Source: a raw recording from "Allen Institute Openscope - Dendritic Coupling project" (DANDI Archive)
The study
Awake, head-fixed mice, free to run on a wheel, watch Gabor sequences or natural movies whose learned patterns are sometimes violated. Two depths of visual cortex are imaged together to ask whether coupling between apical dendrites and cell bodies depends on how well input matches predictions.

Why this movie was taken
It is one excerpt of many sessions, not chosen for its content. Male mouse 631188 (Rbp4-Cre;Camk2a-tTA;Ai93, 149 days), lateromedial visual area. Layer 5 pyramidal neurons express GCaMP6f (brighter when calcium rises). Left: nominal 20 µm, aimed at apical dendrites; right: 295 µm, aimed at cell bodies. Bright cells can ghost into the other panel. Two-photon, 10.7 Hz, 3 raw frames averaged (about 0.28 s per frame), 0 to 44.41 s. Motion-corrected and denoised by the authors; fixed contrast set separately per panel, gamma 0.7; scale not recorded. Movies, with 1 s blanks between: 'Touch of Evil' forward then reversed 0.8–9.8 s; 'flower' reversed then forward 10.8–19.8 s; 'worms' forward 20.8–29.8 s; 'flower' forward then reversed 30.8–39.8 s; 'flower' reversed from 40.8 s. Running speed 0–1 cm/s.

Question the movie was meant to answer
Does fluorescence change in either plane, where and when, and is there any relation between planes or to movie onsets, blanks or reversed playback?

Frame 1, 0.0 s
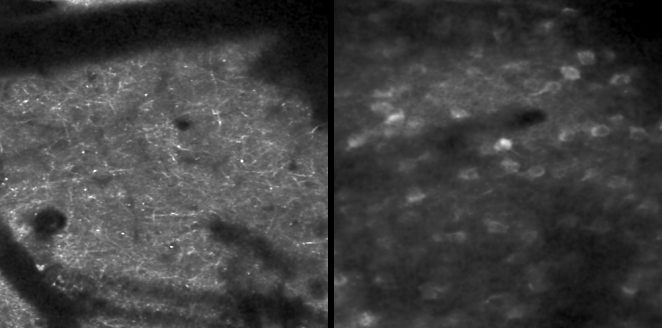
Layer 5 pyramidal neurons, the main output cells of visual cortex, span both planes. Their apical dendrites climb to a tuft just under the pia, where feedback from other areas largely arrives, while basal dendrites and the soma gather more local and feedforward drive. In other work, dendritic calcium spikes and back-propagating action potentials link these compartments; this experiment asks whether that link shifts when a movie breaks a learned pattern.

In the superficial plane, the tufts weave a dense neuropil of fine processes and bright puncta, probably dendrite segments cut in cross-section and perhaps spines or some axons. Unlabelled blood vessels run through it as dark bands and round profiles. In the deeper plane, sparse somata lie around a dark vessel or its shadow, many as rings because GCaMP6f is largely kept out of the nucleus. One soma beside the vessel is far brighter and has a thin process attached.

The first movie has not started, so this is a nearly stationary mouse before the clip. A single frame cannot separate high calcium from strong GCaMP expression, so that bright soma may be firing or simply well labelled. Nor can any tuft branch yet be assigned to a particular soma.

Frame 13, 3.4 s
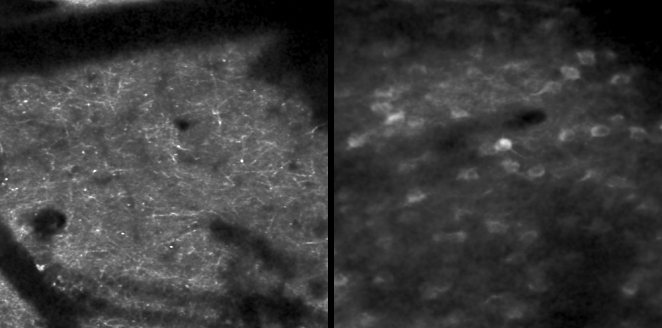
A few layer 5 somata show brief calcium transients while most hold steady, which probably reflects sparse spiking rather than a population-wide response to the first movie. At 0.0 s a soma in the lower corner of the deep plane, far from the vessel, was bright. It fades within about a second, so its decline began before the 0.8 s onset. By 1.1 s two others have brightened: one cut off by the field edge, and one above the main cluster. The upper cell starts to rise slightly at 0.6 s, peaks at 0.8 s and is mostly dim by 1.7 s, while the edge cell peaks at 1.1 s and is dim by about 2.2 s, consistent with calcium clearance and GCaMP6f decay after a short burst. The edge cell's timing fits a movie-onset response; the upper cell seems to have begun before the movie, so one presentation cannot separate onset drive from spontaneous firing.

The bright soma beside the vessel barely changes, favouring strong labelling or a high calcium baseline over a discrete burst.

In the tuft plane, a short dendritic segment near the edge brightens weakly, peaking at 0.8 s and back down by 1.4 s. This overlaps the rise of both somata, but no visible continuity links it to either cell.

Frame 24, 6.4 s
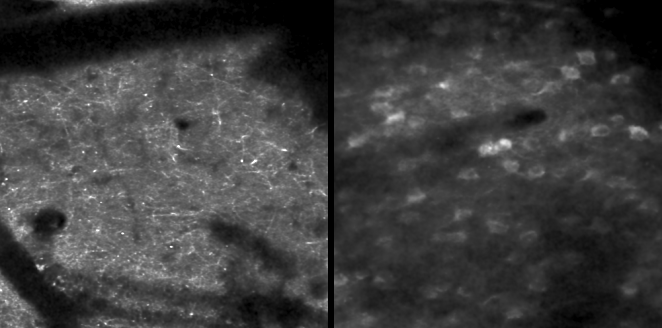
Layer 5 activity stays sparse but now includes brief episodes in which both planes light up together. At 4.5 s, a soma well below the vessel brightens together with a short tuft segment, and both are dim again by 5.0 s, consistent with small spike bursts or local calcium entry. Another tuft segment flashes at 5.0 s without an obvious somatic partner. Its soma may lie outside the field, or the event may be local to the dendrite.

At 6.4 s a larger group joins in: the formerly dim soma touching the persistently bright one, a cell near the lateral edge of the deep plane, and a compact profile above the vessel, alongside several neighbouring tuft segments. These do not match the active somata in position or shape, arguing against simple ghosting. Back-propagating spikes, dendritic calcium spikes or shared input could produce this timing, but it does not prove they are the same neurons. All this occurs within the first movie, away from its onset.

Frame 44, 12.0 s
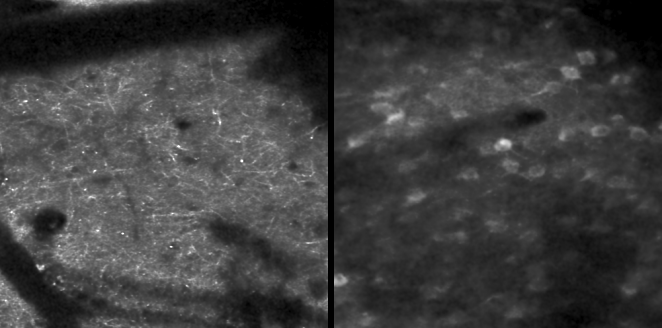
Layer 5 activity moves among separate somata, then falls quiet before the first movie ends. By 7.0–7.3 s most of the 6.4 s group has faded. A soma beyond the dark band, near the edge of the main cluster, fires the strongest burst at 7.0 s, while a ring-shaped soma beside the vessel, a cell above the vessel and a few others brighten. The ring cell dips, rises again at 7.8 s, is still bright at 8.4 s and back near baseline by 9.2 s, so it probably fired more than once. Nothing here shows that one cell drives the next.

The two planes match only loosely. At 7.0–7.3 s several somata are active with little change in the tufts, but at 8.1 s two tuft segments flash alongside another set of somata. In primary visual cortex, about 40% of layer 5 somatic events did not reach the tuft (PMC6974354), so silent tufts are expected, and these cells' tufts may also lie outside the field.

The lull begins before the 9.8 s blank, so the blank did not cause it. The edge cell from 6.4 s brightens again inside the blank, peaking at 10.6 s beside two tuft flashes, so it was not answering the reversed 'flower' movie that starts at 10.8 s. That onset evokes no widespread response; one soma cut by the opposite edge is bright at 12.0 s.

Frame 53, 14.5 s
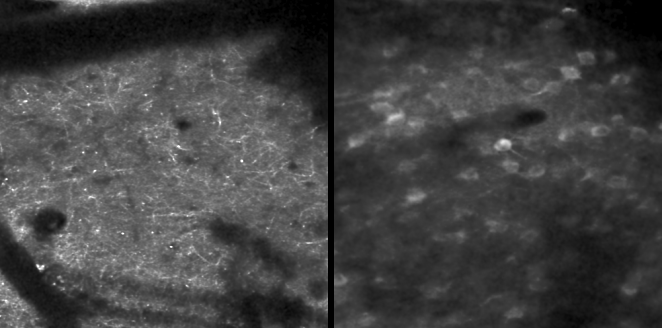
Layer 5 stays in its sparse mode during reversed 'flower', with single somata taking turns while most of the population holds steady. The soma cut by the field edge that was bright at 12.0 s fades by 12.3 s, as expected when calcium is cleared after a short burst. A different soma, at the upper edge of the deep plane, brightens by 13.4 s, stays bright through 14.2 s and is weaker but still visible at 14.5 s, so it probably fired more than once. The edge cell that was active around 11 s has dimmed. The general background of the deep plane climbs slightly from about 13.7 s, so faint gains in other cells by 14.5 s cannot be read as firing.

The tufts are largely steady during the upper-edge cell's event, again showing that somatic activity need not appear in the sampled dendrites. One thin tuft process becomes slightly clearer from 14.2 s, but no soma can be assigned to it.

These events come more than two seconds after movie onset, so they are not onset responses; they could reflect particular movie content or spontaneous firing.

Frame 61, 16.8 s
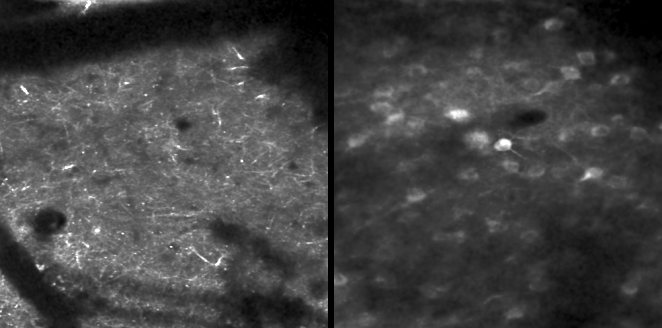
The persistently bright soma beside the vessel fires a strong burst: calcium jumps by 14.8 s, fills the ring and lights the proximal dendrites at 15.1 s, falls steeply by 15.6 s, then settles to a raised level through 16.8 s. My earlier reading of it as merely well labelled or high at baseline was incomplete. A second soma, near the upper edge but distinct from the 14.5 s cell, peaks around 15.6 s. A faint spot inside the tuft plane's vessel matches its position and time course and is probably its ghost; so, probably, is the central glow under the vessel-side soma at 15.1 s.

The tufts join this first burst. A star-shaped and a curved segment near one edge and a process beyond the corner vessel, all far from the ghost, flash at 14.8–15.1 s and are dim by 15.4–15.6 s. They could belong to the bursting cell or to others sharing its input. Another segment, away from the centre, flashes at 15.6 s. Several scattered tuft segments then light up from 16.5 s, more by 16.8 s, as a soma above the dark band, a cell with a process and a blurred, probably out-of-focus profile brighten. Sampling is too slow to order the compartments.

If the halves are equal, playback turned forward near 15.3 s, but the first burst precedes that.

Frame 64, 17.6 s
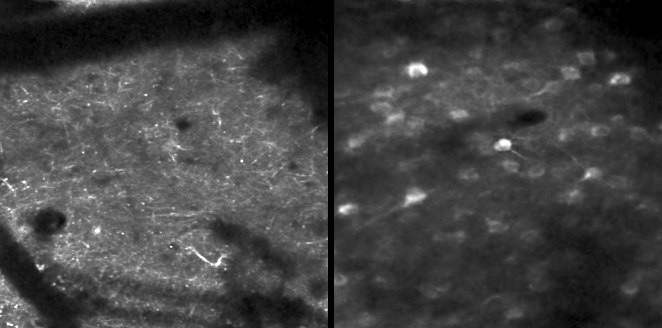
Activity passes to a new set of layer 5 somata as the tuft episode crests and winds down, so the two planes come apart again. The soma above the dark band and the blurred profile fade by 17.3 s. The scattered tuft segments are strongest at 17.0 s and most are weakening by 17.3 s, although a small group at one edge peaks only then. The cell with a process peaks at 17.0 s, then declines.

One V-shaped tuft segment follows a similar course, rising at 16.8 s, strongest at 17.0–17.3 s and still visible at 17.6 s. It could belong to that cell, but one coincidence does not establish a connection.

A ring-shaped cell rises from about 17.0 s and an edge cell from 17.3 s; both are bright at 17.6 s, when a third soma jumps, its tapering process lighting up at the base. These are probably fresh spike bursts, with calcium entering the proximal dendrite of the third. The late tuft group lies near the edge cell's position but rises earlier, at 17.0 s, so it does not clearly follow these somata, and the tufts are fading overall as they fire. No onset or blank falls here, so specific movie content or spontaneous firing remain possible drivers.

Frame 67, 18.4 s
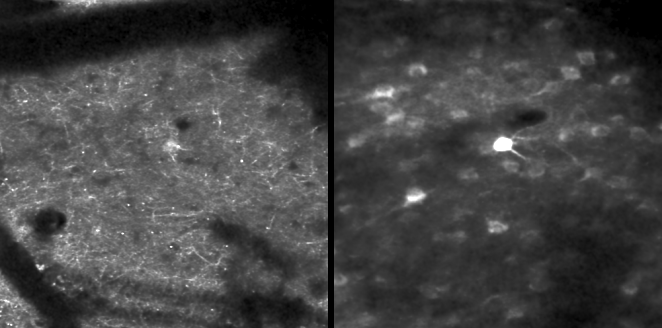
The vessel-side soma fires a second strong burst: its calcium jumps between 18.2 and 18.4 s, and its proximal dendrites brighten with it. If playback reversed near 15.3 s, its two bursts (about 0.5 s before and 3 s after) fall on different movie content, which weakens the case for one triggering image, though it does not exclude visual drive.

The central tuft-plane glow at 18.4 s lies at this soma's matching position, so it is probably a ghost. The process beyond the corner vessel, which flashed with the soma's 15.1 s burst, starts to brighten again at 18.4 s. It lies far from the ghost, so it may be a distant tuft branch of this cell or of one sharing its input; no trunk is visible.

Around the soma, the edge cell fades first. The ring cell and the soma with the tapering process peak at 17.9 s, but the ring cell declines faster, so the other probably fired longer. A lower soma rises at 17.9 s and an upper one from 18.2 s.

The V-shaped tuft segment drops sharply by 17.9 s. Apart from the corner process, no clear new tuft event accompanies these somata, so much somatic spiking again occurs without visible calcium in the sampled tufts.

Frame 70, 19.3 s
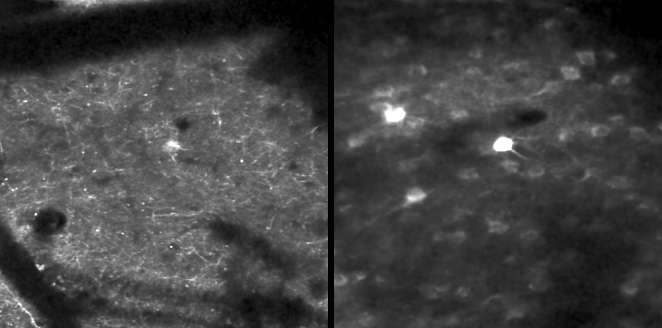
A new layer 5 soma in the cluster to one side of the vessel fires a strong burst just as its recently active neighbours wind down. It brightens slightly at 19.0 s, then jumps by 19.3 s until its whole profile is saturated, probably because spikes accumulated over a few hundred milliseconds. The vessel-side soma peaks near 18.7 s, when its proximal dendrites are brightest; the dendrites have lost most of that signal by 19.3 s, while the soma itself still saturates the display. The central glow in the tuft plane rises and falls with it, strengthening the ghost reading. The process beyond the corner vessel also peaks at 18.7 s and fades by 19.3 s, so it follows this burst as it followed the one at 15.1 s.

The upper soma, the lower ring-shaped soma and another cell in the cluster dim within about half a second, while the soma with the tapering process fades more gradually.

A second, long thin process beyond the corner vessel lights up at 19.0 s and is clearer at 19.3 s. It overlaps the new somatic burst, but its shape and position rule out a simple ghost, and no continuity links the two. Both events precede the 19.8 s blank, so the end of the movie did not trigger them.

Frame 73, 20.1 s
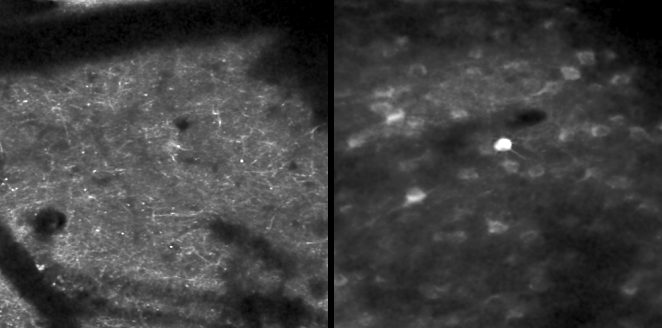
Layer 5 firing subsides into the blank that starts at 19.8 s, with small late bursts in single cells. The cluster soma that saturated at 19.3 s loses much of its signal by 19.6 s and keeps fading, leaving a crescent of cytoplasm, as expected when spiking stops and GCaMP6f releases calcium. The vessel-side soma looks slower because it still saturates the display; its proximal dendrites are already close to their pre-burst level by 19.8 s.

The soma with the tapering process brightens again at 19.6 s before dimming, so its gradual fade was probably prolonged by extra spikes. The lower ring-shaped soma that fired near 18 s rises again at 19.6 s, peaks near 19.8 s and is weaker by 20.1 s; its rise precedes the blank, so movie offset did not start it.

The thin superficial process beyond the corner vessel has gone dark by 19.6 s, implying a brief event, and no new tuft response is evident. The central ghost fades with the vessel-side soma. So far, the blank evokes no visible population response.

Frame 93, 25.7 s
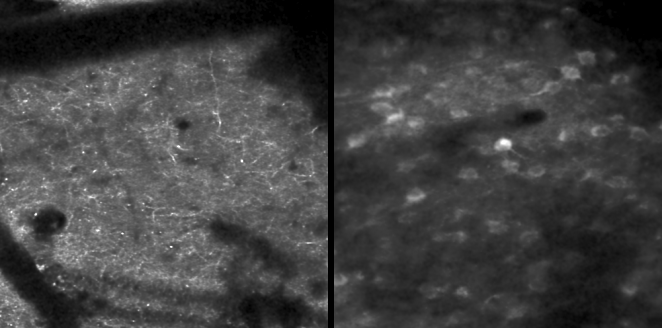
Layer 5 is quiet through the blank, then a few single cells burst early in 'worms'. At 20.9 s, just after the 20.8 s onset, the vessel-side soma shows its darker centre again and the central ghost weakens with it. By 21.2 s the cell with a process that fired at 17.0 s rises sharply, peaking at 21.5 s together with two short tuft segments. A soma cut by the field edge follows, saturating at 22.1 s and dim by 22.9 s. The first cell's timing fits a response to onset or early content, but one trial cannot tell. The V-shaped tuft segment that lit up with this cell at 17.0 s stays dark, which argues against that pairing, although back-propagating signals often fail on the way to the tuft (PMC6974354).

The vessel-side soma rises modestly until about 22.1 s, so its long raised level probably includes further spikes. Two small tuft processes near the lower edge brighten at 22.3–23.2 s as a lower soma fires. After that the plane is mostly quiet.

A long, thin superficial process grows faintly visible from about 25.1 s and remains so at 25.7 s, without a sharp jump. Such a slow, weak rise is not a clear dendritic spike; modest dendritic calcium, an axon or a slight depth shift are possible. A small, distant soma brightens briefly at 25.7 s.

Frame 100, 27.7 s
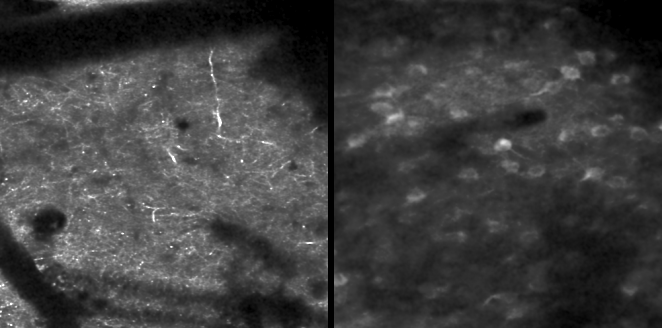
Several apical tuft branches of the layer 5 neurons now enter a strong, shared calcium event while the cell-body plane stays mostly quiet. The long branch from 25.7 s brightens only slowly until 27.4 s, then jumps at 27.7 s along its length, about three times clearer than one frame earlier. A segment beyond its branch point brightens one frame earlier, at 27.4 s. A short dendrite near the small central vessel and an L-shaped one farther away also brighten by 27.7 s.

Such extensive signal fits dendritic calcium spikes or back-propagating bursts better than input to single spines. The branches could belong to one neuron or to several sharing input. The deep plane lacks matching shapes, arguing against ghosts.

One soma with short processes, the cell that fired at 21.5 s, brightens from 27.1 s and is slightly dimmer by 27.7 s. It leads the main tuft jump, but no continuity makes it the parent. A soma cut by the field edge begins to rise at 27.7 s. The vessel-side soma is back near its resting brightness. With 'worms' playing for almost 7 s, this is not an onset or blank response.

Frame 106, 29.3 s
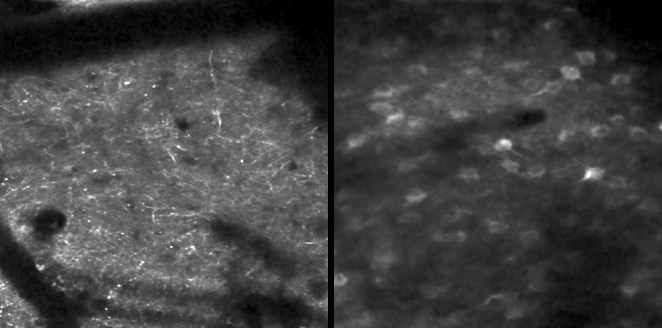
The shared tuft event crests at 27.9 s and stays strong through 28.2 s. The long branch, the short dendrite by the small vessel, the L-shaped one (now showing a second arm) and segments near opposite edges rise and fade nearly together. This common time course strengthens the case for a dendritic calcium spike or back-propagating burst in one neuron's tuft, or in a few synchronised cells. The segment that led at 27.4 s dims as the long branch peaks, so it may belong to another process rather than continuing past a branch point as I suggested.

A second, weaker set follows at 28.8 s: a process beside the small vessel, a hook, the long branch's lower end and segments farther to the side. The upper long branch keeps fading, suggesting different dendrites crossing there.

In the deep plane, an edge-cut soma rises from 27.7 s and peaks at 28.2 s, and the soma with short processes bursts from 28.8 s, overlapping each tuft episode in turn. The edge-cut soma is the one that fired at 1.1 s, when the tuft segment near the same edge also brightened while the other branches stayed dark. That repeat makes this segment a candidate partner for that cell, but it does not make the cell the parent of the whole tuft group. Both episodes precede the 29.8 s blank.

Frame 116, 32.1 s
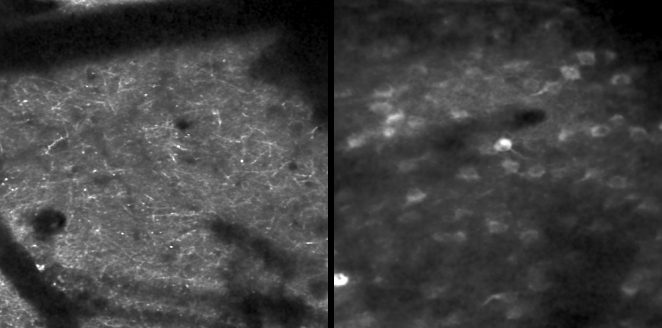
Several layer 5 somata fire just before and into the blank that begins at 29.8 s, then the network quiets before forward 'flower' starts at 30.8 s. A blurred profile and another soma start rising at 29.3 s, and the neighbour touching the vessel-side soma and a lower cell with a process by 29.6 s, so these bursts began during the movie and its ending did not start them. The neighbour peaks at 29.9 s; a cell above the dark band rises only then and peaks at 30.2 s, so an offset response remains possible for that one. By 30.7 s most have dimmed, consistent with short bursts.

The tuft episode is fading: the long branch is mostly gone by 31.3 s, though puncta beside the small vessel brighten at 29.9–30.7 s.

'Flower' onset evokes no evident population response by 31.6 s. At 32.1 s an edge-cut soma saturates, and a thin branched tuft process lights up together with a small soma at nearly the same position in the deep plane. Near the corner vessel, a small tuft spot and a short process brighten in the same frame. The tuft shapes differ from the soma, arguing against a simple ghost, but crosstalk remains possible; one coincidence cannot establish that they belong to one neuron.

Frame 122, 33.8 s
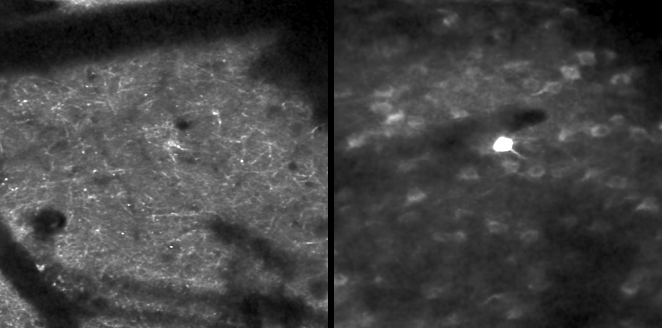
The vessel-side layer 5 soma fires its third strong burst. Its calcium falls until about 32.7 s, rises modestly by 33.5 s, then saturates the soma and brightens the proximal dendrite at 33.8 s. If both 'flower' movies use the same clip in equal halves, this jump comes about 3 s into forward playback, as did the one near 18.3 s. That makes tuning to particular forward content more plausible than my 18.4 s note allowed, but two matches could be chance, and the 14.8 s burst does not fit.

The edge-cut soma, by contrast, clears calcium to near baseline by 33.5 s, while an upper-edge soma bursts at 33.2–33.5 s and is fading by 33.8 s.

The branched tuft process from 32.1 s dims by 32.4 s, when its candidate soma is still rising, which weakens the crosstalk reading. The central tuft glow at 33.8 s is again probably the vessel-side soma's ghost. Two other tuft segments brighten only weakly. The process beyond the corner vessel, which flashed with this soma's first two bursts, stays dark. If it is a branch of this cell, the signal failed to reach it this time, as somatic events in layer 5 often do (PMC6974354); otherwise the earlier matches were chance or shared input.

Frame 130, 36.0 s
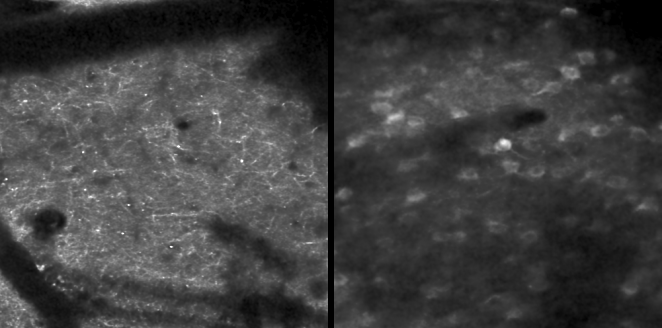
The vessel-side layer 5 soma stops its strong firing and clears calcium through the presumed switch to reversed 'flower', near 35.3 s if the halves are equal. It stays saturated at 34.1 s, drops clearly by 34.6 s, and is close to its resting level by 36.0 s as its proximal dendrite dims. This is consistent with calcium extrusion and buffering plus GCaMP6f unbinding after a burst, although a few late spikes could stretch the tail. The central tuft glow fades alongside it, further supporting a ghost.

Other somata keep firing independently: a cell toward the side of the field rises from 33.5 s, peaks at 34.4 s and subsides over the next second. An upper-edge soma flickers weakly around 34.6 s, falls back by 35.5 s and then fires a separate, stronger burst at 36.0 s. A soma at the opposite edge also brightens at 36.0 s. Both come after the presumed reversal, but two cells in one trial cannot show a reversal response.

The weak tuft signals from 33.8 s fade, and no broad tuft event follows. So far, reversal evokes no evident population response in either plane.

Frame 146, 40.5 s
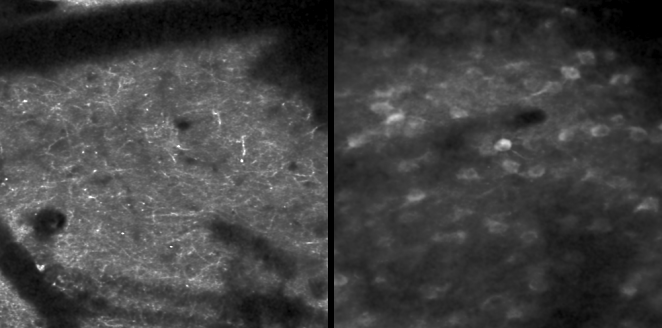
Layer 5 falls back to a quiet baseline through the rest of presumed reversed 'flower', then one tuft dendrite becomes active in the blank. The upper-edge soma peaks at 36.3 s and is dim by 37.4 s, and the opposite-edge soma that lit up at 36.0 s is dark by 36.9 s, so both bursts ended without recruiting neighbours. A small lower soma brightens briefly at 37.4 s. At 38.3–38.5 s several separated short tuft segments flash together as a soma in the crowded cluster near the deep plane's edge brightens; one such match cannot assign any of them to that cell.

The vessel-side soma stays bright but fires no new strong burst. If the halves are equal and the clip is the same, its 14.8 s burst came about 4 s into reversed playback; the equivalent moment here, near 39.3 s, evokes nothing similar, so reversed content does not reliably drive it.

At 40.5 s, about 0.7 s into the blank, a short tuft segment brightens along its length while an edge soma also rises. Their positions and shapes differ, arguing against a ghost, but neither a shared neuron nor an offset response is established.

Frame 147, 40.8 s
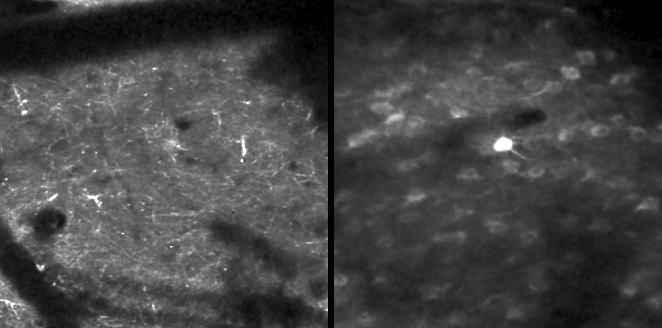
The vessel-side layer 5 soma fires its fourth strong burst: within one 0.28 s step its calcium rises enough to saturate the soma and light several proximal dendrites, while most neighbours hold steady. A soma above the dark band, an elongated profile at the field edge and a cell in the far corner brighten more modestly.

Several separate tuft segments light up together: one near the edge, a branched one, one beside the corner vessel and some beyond it. The short segment that was active at 40.5 s strengthens. No matching shapes lie below, so these are probably real dendritic spikes or back-propagated bursts; only the central glow fits the soma's ghost. The process beyond the corner vessel also flashed with this soma's bursts at 15.1 and 18.7 s, though not at 33.8 s, so it is a candidate distant branch of the same cell. The other segments did not accompany those bursts, so shared input or coincidence is as plausible for them.

Reversed 'flower' starts at 40.8 s, but visual latency and the 40.5 s tuft rise suggest the activity began in the blank. The same onset at 10.8 s evoked nothing similar.

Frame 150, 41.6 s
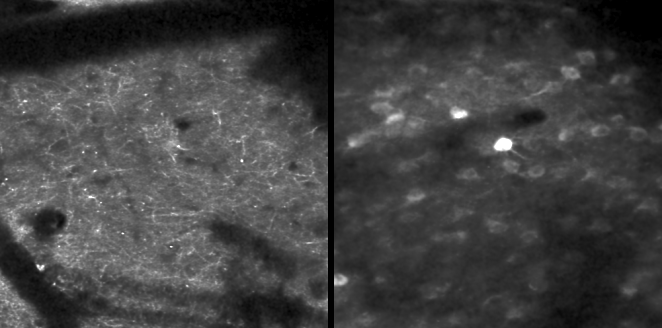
The shared tuft event collapses while the vessel-side layer 5 soma is still loaded with calcium. Its soma and proximal dendrites peak at 41.1 s, together with the central ghost, then decline slowly. The tufts follow at least two time courses: the short segment that led at 40.5 s drops by 41.1 s, whereas the edge, branched and corner-vessel segments hold until 41.1 s and are largely dark by 41.3 s. Thin dendrites generally clear calcium faster than somata because of their high surface-to-volume ratio, so this mismatch does not exclude a shared neuron.

The blurred, elongated profile at the deep plane's edge tracks the second tuft group better, brightening at 41.1 s and fading by 41.3 s, but this does not establish a connection.

Two other somata then fire without new tuft activity. An edge-cut cell rises from 41.1 s and peaks at 41.3 s, while the soma above the dark band climbs through 41.6 s, suggesting sustained spiking. The edge cell's timing fits an onset response, but most of the population stays quiet.

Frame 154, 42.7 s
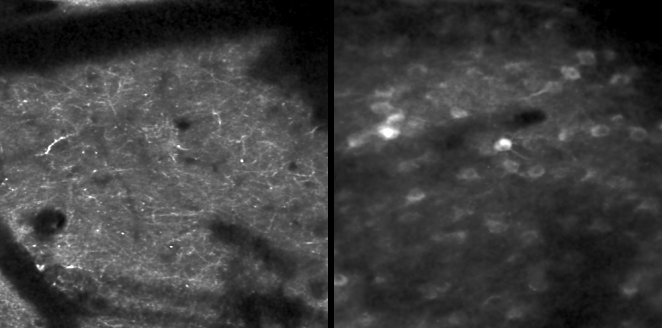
A layer 5 soma and a tuft dendrite almost directly above it become active together for the second time, the closest match between planes so far. The tuft branch is clear at 42.5 s and bright along its length at 42.7 s. The soma, in the crowded cluster near the deep plane's edge, rises slightly at 42.5 s and saturates at 42.7 s. These are the same branch and the same soma that brightened together, more weakly, at 32.1 s, and neither has shown a strong event at any other time. Layer 5 apical dendrites often run roughly vertically, so these could be one neuron in which tuft and somatic spiking go together. The branch's thin, forked shape is unlike the compact soma, arguing against a simple ghost, but no trunk is visible, and the branch's apparent lead is too slight to establish direction.

A second thin process and a small spot near the corner vessel also brighten at 42.7 s, as they did faintly at 32.1 s. They may be further branches of the same tuft, or another cell sharing its input.

Meanwhile, the edge-cut cell and the soma above the dark band fade by 42.2 s, and the vessel-side soma settles toward its resting level. The paired event comes nearly 2 s after movie onset, too late for a simple onset response.

